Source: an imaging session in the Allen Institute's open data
# Inhibitory cells in visual cortex hold a level set by the picture, whether or not the mouse acts on it

Twenty-seven minutes into this hour of training, a mouse that had been reporting picture changes well stopped doing so. Even before that, it had let one of its eight pictures pass almost every time. The inhibitory neurons of its primary visual cortex reflected these lapses only weakly. They went on identifying the pictures, and while the mouse worked their average response to a change was as large on misses as on successes.

Besides a slow rise over the hour, two things moved them far more: whether the animal was running, and which picture was being repeated. One picture was the favourite of about half the cells or more. It held the population above the least effective picture by three times the average response to a flash, straight through the grey gaps between flashes. A small group of mostly deep cells did the reverse. In this patch of cortex, the flash responses of interneurons are ripples on a much larger standing level.

## The circuit and the experiment

Cortical inhibition comes from several families of cells. Parvalbumin cells inhibit the bodies of excitatory neurons, and somatostatin (SST) cells inhibit their dendrites. VIP cells mainly inhibit SST cells and are inhibited by them in return. Neurogliaform cells, common near the surface, release GABA diffusely. Here all the families carried the calcium indicator jGCaMP8s, so they were seen together but cannot be told apart. Every family name attached to a group below is a guess.

The recording covers 474 cell bodies in a four-month-old female, with cells seen in two planes counted once. They lay in eight stacked planes 400 µm wide, from 42 to 298 µm deep (roughly layers 1 to 3), each imaged about 11 times a second. Activity is given as percent fluorescence above baseline (ΔF/F), and differences as percentage points.

The mouse was at the training stage that introduces natural pictures. A picture flashed for 250 ms, followed by 500 ms of grey, and repeated until another replaced it. Licking just after a change earned water, and licking early postponed the change. The eight pictures are named here by their catalogue numbers. The mouse reported 96 of 123 changes (78%) in the first 27 minutes, having by then earned about a millilitre, and 5 of 118 (4%) afterwards. It ran at around 40 cm/s for much of both periods, so working and not working can be compared during similar locomotion.

The lick sensor still registered about 1,500 contacts after the mouse quit, but 87% came during running, against 10% before, and they may not have been licks. Because they postponed changes, most later changes arrived when the mouse was slowing or at rest.

## 1. Each picture sets a level that outlasts the flash

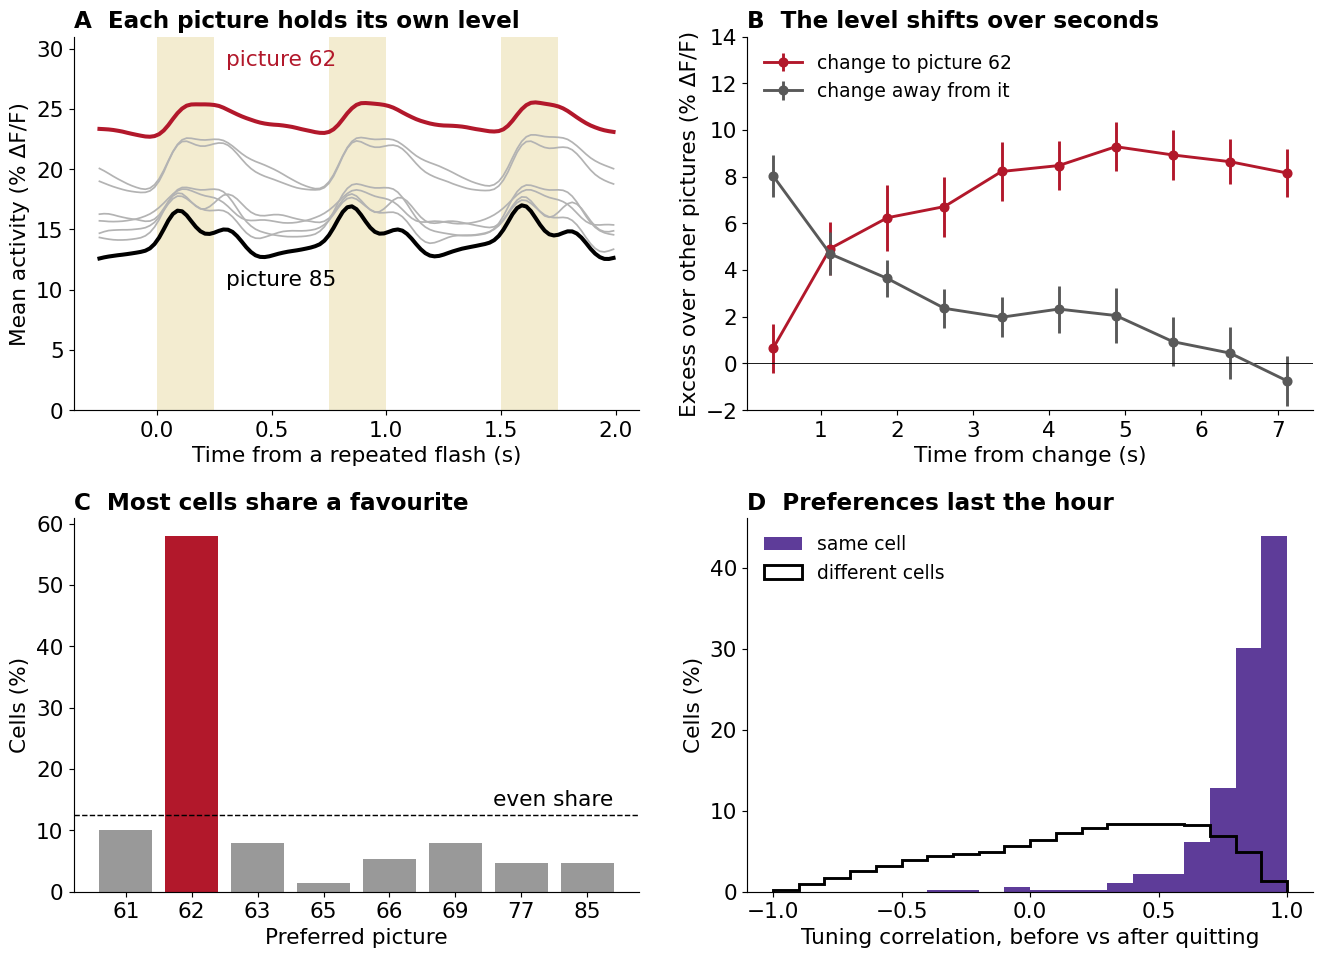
During running, the population averaged 24.6% while picture 62 was repeating and 14.4% while picture 85 was (panel A; shading marks flashes). A single repeated flash added only about 3 points. The difference between these two pictures was 10.4 points during the flash and still 10.0 points at the end of the gap, when the screen looked the same in both cases. Activity in the last moments of the gap identified the picture on 97% of held-out flashes, against 99% during the flash itself and a chance level of one in eight.

The level took time to build (panel B). After a change to picture 62, the excess over other pictures was under 1 point in the first flash cycle, about 5 in the second, and about 8 by the fifth, three seconds in. It faded over a few seconds once the picture was replaced.

Nearly every cell (469 of 474) distinguished the pictures better than shuffled labels allow. Of those, 272 were most active under picture 62 (58%, panel C), a share that falls to just under half depending on which flashes are counted. This was a preference in standing level only. The jump at each flash was largest for pictures 63, 66 and 77, nearly 4 points against about 2 for picture 62.

Running speed does not explain the shared favourite, since it averaged 42 to 45 cm/s under every picture, and the same picture led when the mouse stood still. The surrounding mesh of inhibitory processes, the neuropil, also preferred picture 62. Subtracting its light in full, more than is normally done, still left 48% of cells with that favourite.

Preferences were stable (panel D). A cell's tuning across the eight pictures correlated at a median of 0.88 between the working and non-working periods. Interleaved samples of the hour gave 0.90, and pairs of different cells gave 0.26. Seventy percent of cells kept their favourite, against 71% between interleaved samples. Drift was slight: neighbouring quarters of the hour correlated at 0.85, the first and last at 0.80.

Slow clearance of calcium must contribute to the persistence, but it is probably not the whole cause. When the mouse stopped to drink, the same population fell with a time constant of about half a second. At that rate a signal ending with the flash would lose roughly half its size across the gap. One guess is that repeated pictures shift the balance among interneurons that inhibit one another, and the balance relaxes more slowly than the flashes arrive. The level could equally be inherited from slow adaptation earlier in the visual pathway. Whether the mouse uses this trace to remember the last picture is unknown.

## 2. Some cells climb in the gaps and others follow the flash, in a mix that shifts with depth

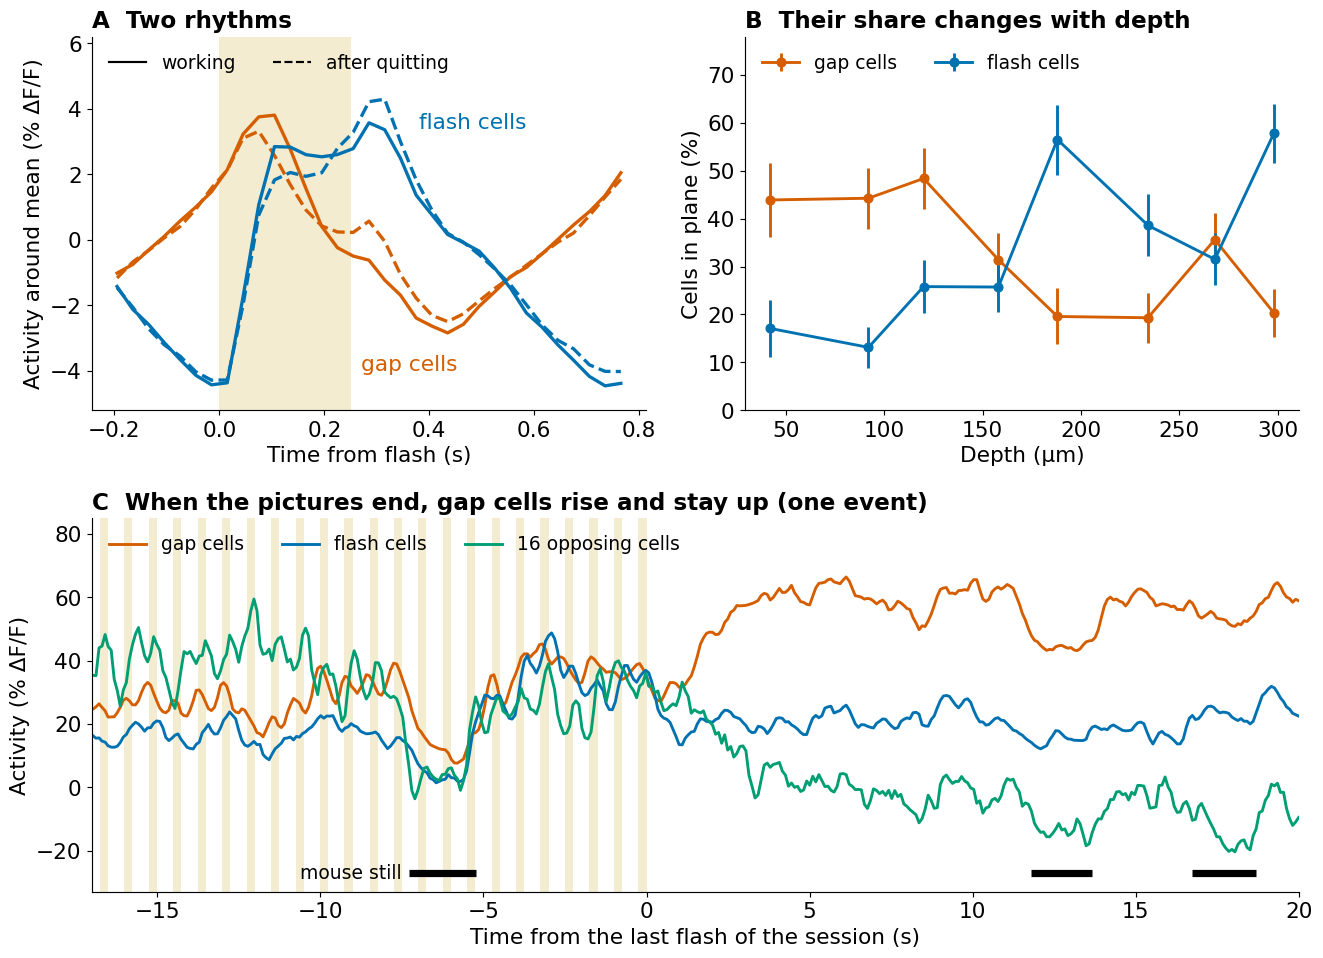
A third of the cells (156) grew more active late in the grey gap, peaked about 0.1 s into the next flash, and then fell while the picture was still on. Call them gap cells. Another third (157), the flash cells, jumped at picture onset, rose again at its offset, and declined through the gap (panel A). These are the ends of a continuum, with the remaining cells weak or mixed.

A cell's rhythm was reliable. Of 135 cells that climbed in one half of the trials, 132 also climbed in the other half. The climb belonged to the cell bodies: during running, about nine in ten gap cells brightened even in raw fluorescence, while the neuropil around them dimmed.

The mixture changed with depth (panel B). From 42 to 120 µm, 46% of cells were gap cells and 19% were flash cells. From 234 to 298 µm the shares were 26% and 42%. The gradient was uneven, with a second concentration of gap cells at 268 µm. The groups also differed in tuning: picture 61 was the second best picture for gap cells as a group, but the worst for 54% of flash cells.

In other work on this task, VIP cells ramp up between familiar pictures and are suppressed when the picture appears (Garrett et al., 2020, eLife). Many gap cells are therefore probably VIP cells. But gap cells were just as common at 42 µm, in layer 1, where neurogliaform cells and their relatives far outnumber VIP cells, so the rhythm is unlikely to belong to one family. It is already present at the first natural-picture stage of training, though how many days this mouse had seen the pictures is unknown.

Such a ramp could be anticipation of the next flash, or recovery from inhibition caused by the last one. It needed no interest in the task: the climb was 2.8 points while the mouse worked, 2.5 after it quit, and still 2.0 when it stood still. And when the pictures ended for good, gap cells doubled their activity, from 29% to 57%, and stayed up for the remaining 20 seconds (panel C). That exceeded any equally long stretch of the task, although the mouse was running more slowly. The rise occurred in 139 of the 156 cells.

This looks like release from inhibition, but it was a single event, and it began after a pause of about a second instead of continuing the ramp smoothly. Nor was the absence of pictures enough to produce it. In the 20 seconds before the first flash, gap cells averaged 16%, the same as in the first five minutes of the task at the same running speed. The final rise may be a rebound from an hour of stimulation, or surprise at the missing pictures, and the cause of the ramp remains open.

## 3. Most interneurons fluctuate together, and sixteen go the other way

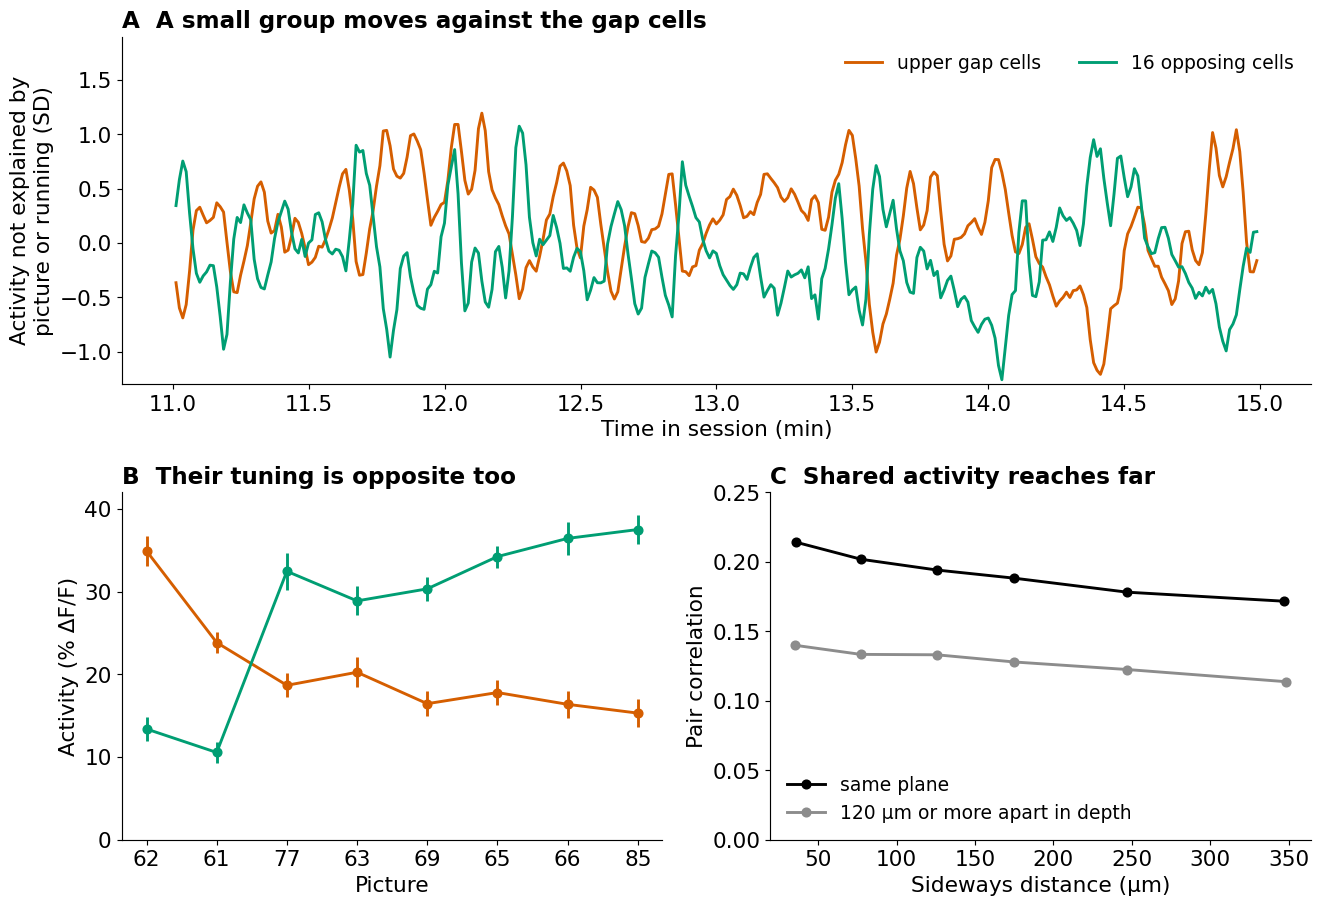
Beyond what pictures, running and slow drift explain, the cells shared waves of activity lasting several seconds. The average pair correlated at 0.15, or 0.09 with neuropil light subtracted in full. One common fluctuation carried 19% of this leftover variance, against under 1% for time-shuffled cells, and 95% of cells followed it in the same direction.

Sideways distance mattered little (panel C). Within a plane, correlation fell from 0.21 for neighbours closer than 50 µm to 0.17 for cells more than 300 µm apart. Depth mattered more: cells separated vertically by 120 µm or more averaged 0.13. Similarity of picture tuning behaved alike, at 0.25 within a plane and 0.17 across those depths. The shared input therefore seems to be wider than the field of view and partly specific to layers. Arousal is a plausible source, but it was not measured.

Sixteen cells, 3% of the total, moved against the gap cells of the upper 200 µm (panel A). All sixteen were picked out in half the recording and kept their sign in the other half. The two group averages correlated at −0.47. Twelve of the sixteen lay at 234 µm or deeper, and eleven were flash cells.

Their picture tuning mirrored that of the upper gap cells (panel B; correlation −0.84). Under pictures 61 and 62, the gap cells' two best, they were about a third as active as under the other six. When the pictures ended, they dropped from 31% to about zero as the gap cells rose. Running, in contrast, raised all sixteen, just as it raised the gap cells.

The strength of this opposition is uncertain, because it depends on removing neuropil light. With no removal only three cells stayed negatively correlated, and with a reduced removal eight to eleven did. Other signs of it needed no such removal. In raw fluorescence, thirteen of the sixteen were dimmer under picture 62 than under 85, and fifteen dimmed at the end of the session while their surroundings brightened.

VIP and SST cells are known to have complementary contrast tuning, with VIP cells favouring weak stimuli, and models attribute an important role to their mutual inhibition (Millman et al., 2020, eLife). A reasonable guess is that the sixteen are SST cells. Pictures 61 and 62 may offer little contrast or pattern to this part of the visual field, leaving SST cells quiet and releasing the interneurons they inhibit. The shared favourite may then be a picture that suppresses them little. Release cannot be the whole explanation, because picture 61 quietened the sixteen just as much and left the population at an ordinary 17%. The pictures themselves were not available to test this.

## 4. The cortex registers a picture that the mouse ignores

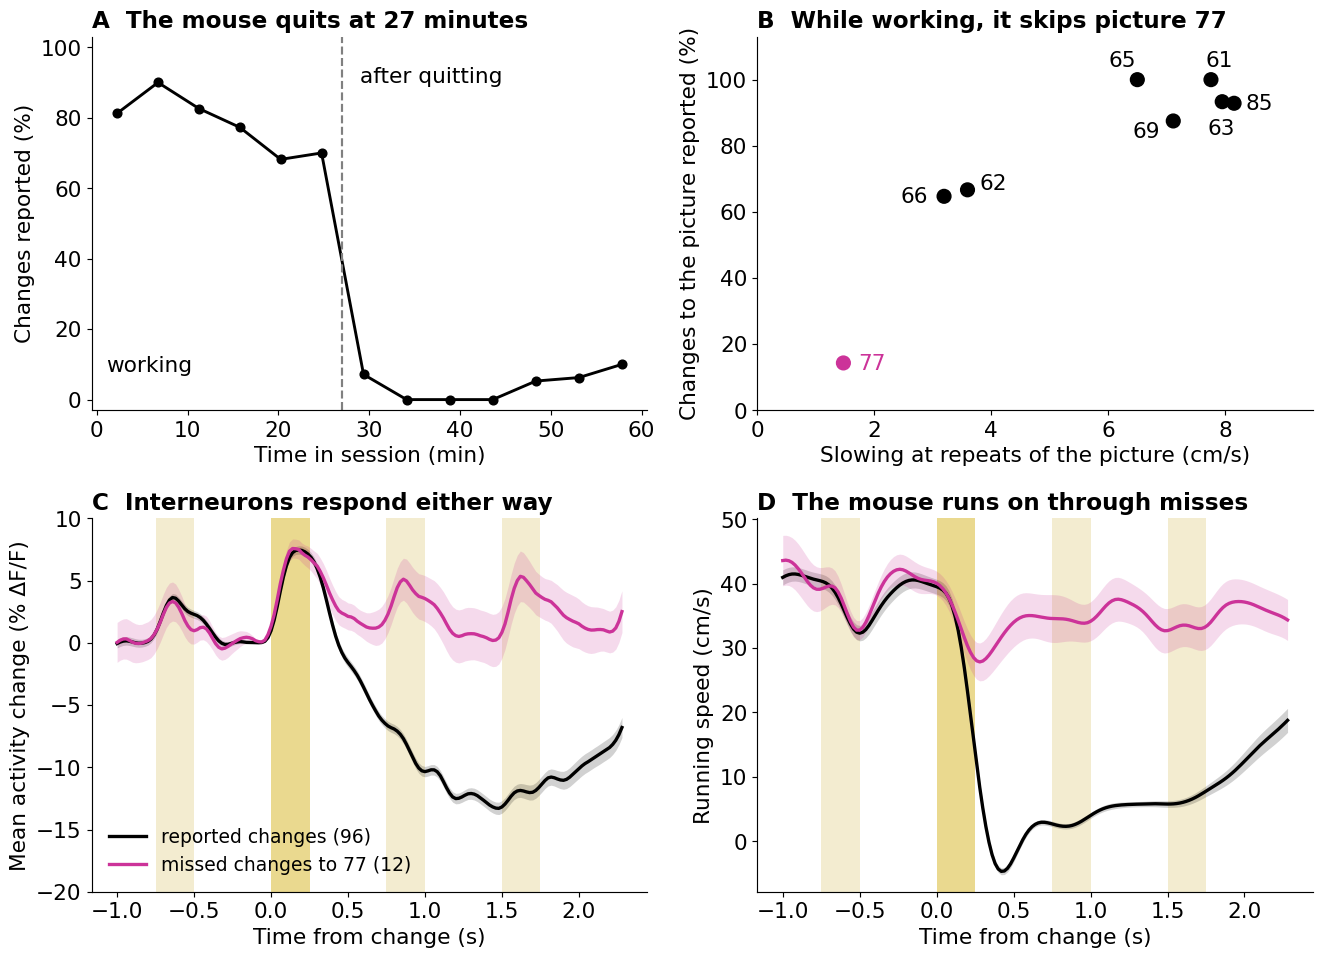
Before it quit (panel A), the mouse reported only 2 of 14 changes to picture 77, against 94 of 109 changes to the other pictures. It reported all 14 changes away from picture 77.

Its running showed the same bias on trials with no change. The working mouse braked briefly at repeated flashes, as though preparing to stop and lick. It slowed by 6.5 to 8.2 cm/s for the five pictures it reported best, by about 3.5 for two middling ones, and by only 1.5 for picture 77 (panel B). Across the eight pictures, slowing and success correlated at 0.91, though picture 77 weighs heavily in that figure. The animal may have learned that certain pictures are worth stopping for, alongside the rule that changes are, or some pictures may simply catch its attention better.

The interneurons had no comparable blind spot. A change raised the population by 7.1 points in the first third of a second, against 2.9 for the preceding repeat. Half the cells (237) responded more to a picture when it was new than when it was repeated, and 70 responded less. Relief from adaptation in the excitatory input is the simplest explanation.

This response was 7.1 points on reported changes and 7.2 on all 27 misses, with the difference confined to about ±1.4 points. Nine of those misses were near things, with the mouse stopping and licking just too late. But on the twelve missed changes to picture 77, which the mouse mostly ran through, the response was again 7.1 (panels C and D). The cells' pattern of responses identified picture 77 correctly on all twelve. It also separated a change from a repeat about as well as on successes, with scores of 0.99 and 0.97, where 0.5 is chance and 1 is perfect.

The mix of responding cells did differ. On those twelve misses gap cells responded less than on successes (2.4 against 5.5 points) and flash cells more (14.0 against 11.0). The mix varied as much among the pictures the mouse did report, so this may be the signature of picture 77 and not of missing it. Evidence of both the picture and the change was present in these interneurons. The failure may lie in how later circuits weigh it.

## 5. Quitting leaves the visual responses largely intact

When the mouse quit, its braking at each flash all but vanished, from an average of 5.7 cm/s to about 1 or less. The interneurons carried on. During running, activity patterns from the working period identified the picture on 98% of later repeated flashes. The response to a repeat slipped only from 3.0 to 2.6 points, with a little less at picture onset and a little more at offset.

The response to a change was smaller after quitting, partly because of locomotion. It was 3.2 points when the mouse stood still, and 5.1 points across all running trials, which included some where the mouse was already slowing down. When the mouse was holding its speed as the change arrived, the response was 5.2 to 6.6 points, depending on what counts as holding speed (22 to 36 changes), against about 7.3 while it worked. Changes thus still evoked about twice the response to a repeat, with a loss of 10 to 30% that so few trials leave uncertain.

One thing did change substantially. At similar running speeds, cells below 200 µm rose from 12% in the first ten minutes to 28% in the last ten, and upper cells from 12% to 20%. The deep rise was well under way before the mouse quit, reaching 18% in the second ten minutes, and the neuropil brightened too. Growing satiety and slow optical drift are both possible causes, and this session cannot separate them.

## 6. Running lifts the network, and drinking brings it down

Locomotion had the largest effect of all. After the mouse quit, it alternated between sprints and rests, and the population averaged 22% during running and 5% at rest. Running raised 427 cells (90%) and lowered 14. The gain was larger below 200 µm than above, 22 against 14 points. Neuropil followed running as well, so some shared optical contribution is possible. The breadth of the effect agrees with earlier work showing that VIP, SST and parvalbumin cells all increase their activity with running during visual stimulation (Pakan et al., 2016, eLife).

Each success therefore ended in a collapse of interneuron activity, visible in panel C of the last figure. About a second after the mouse stopped to drink, the population had fallen from 15% to 2%. In all, 423 cells fell and only 15 rose. Unrewarded stops in the same period produced a smaller fall, from 17% to 10%, and about 6 points of the difference remained after allowing for speed, starting level and time. Spontaneous stops after quitting produced a fall as large as drinking did, but started and ended higher (23% to 9%). Stopping thus explains much of the collapse, and reward or the act of licking may add the rest.

Reward activates most VIP cells across the cortex during early learning of an auditory task (Szadai et al., 2022, eLife). No such widespread rise appeared here. In a mouse that halts from a sprint to drink, the loss of running-related drive, perhaps cholinergic, may swamp it.

## What this session suggests

In this one mouse, upper-layer inhibition worked on three timescales. Starting or stopping a run raised or lowered almost all cells within a second. The repeating picture set, over a few seconds, the balance between a large group of cells and a small opposing one. Each flash then briefly shifted activity from gap cells to flash cells. Apart from a slow rise of unknown cause, these patterns changed only modestly when the animal stopped acting on what it saw. Because interneurons inhibit each other, none of this translates directly into more or less inhibition of excitatory cells, which were not recorded. The clearest prediction is molecular: the sixteen opposing cells should prove to be mostly SST cells, and the gap cells below layer 1 should be enriched for VIP.

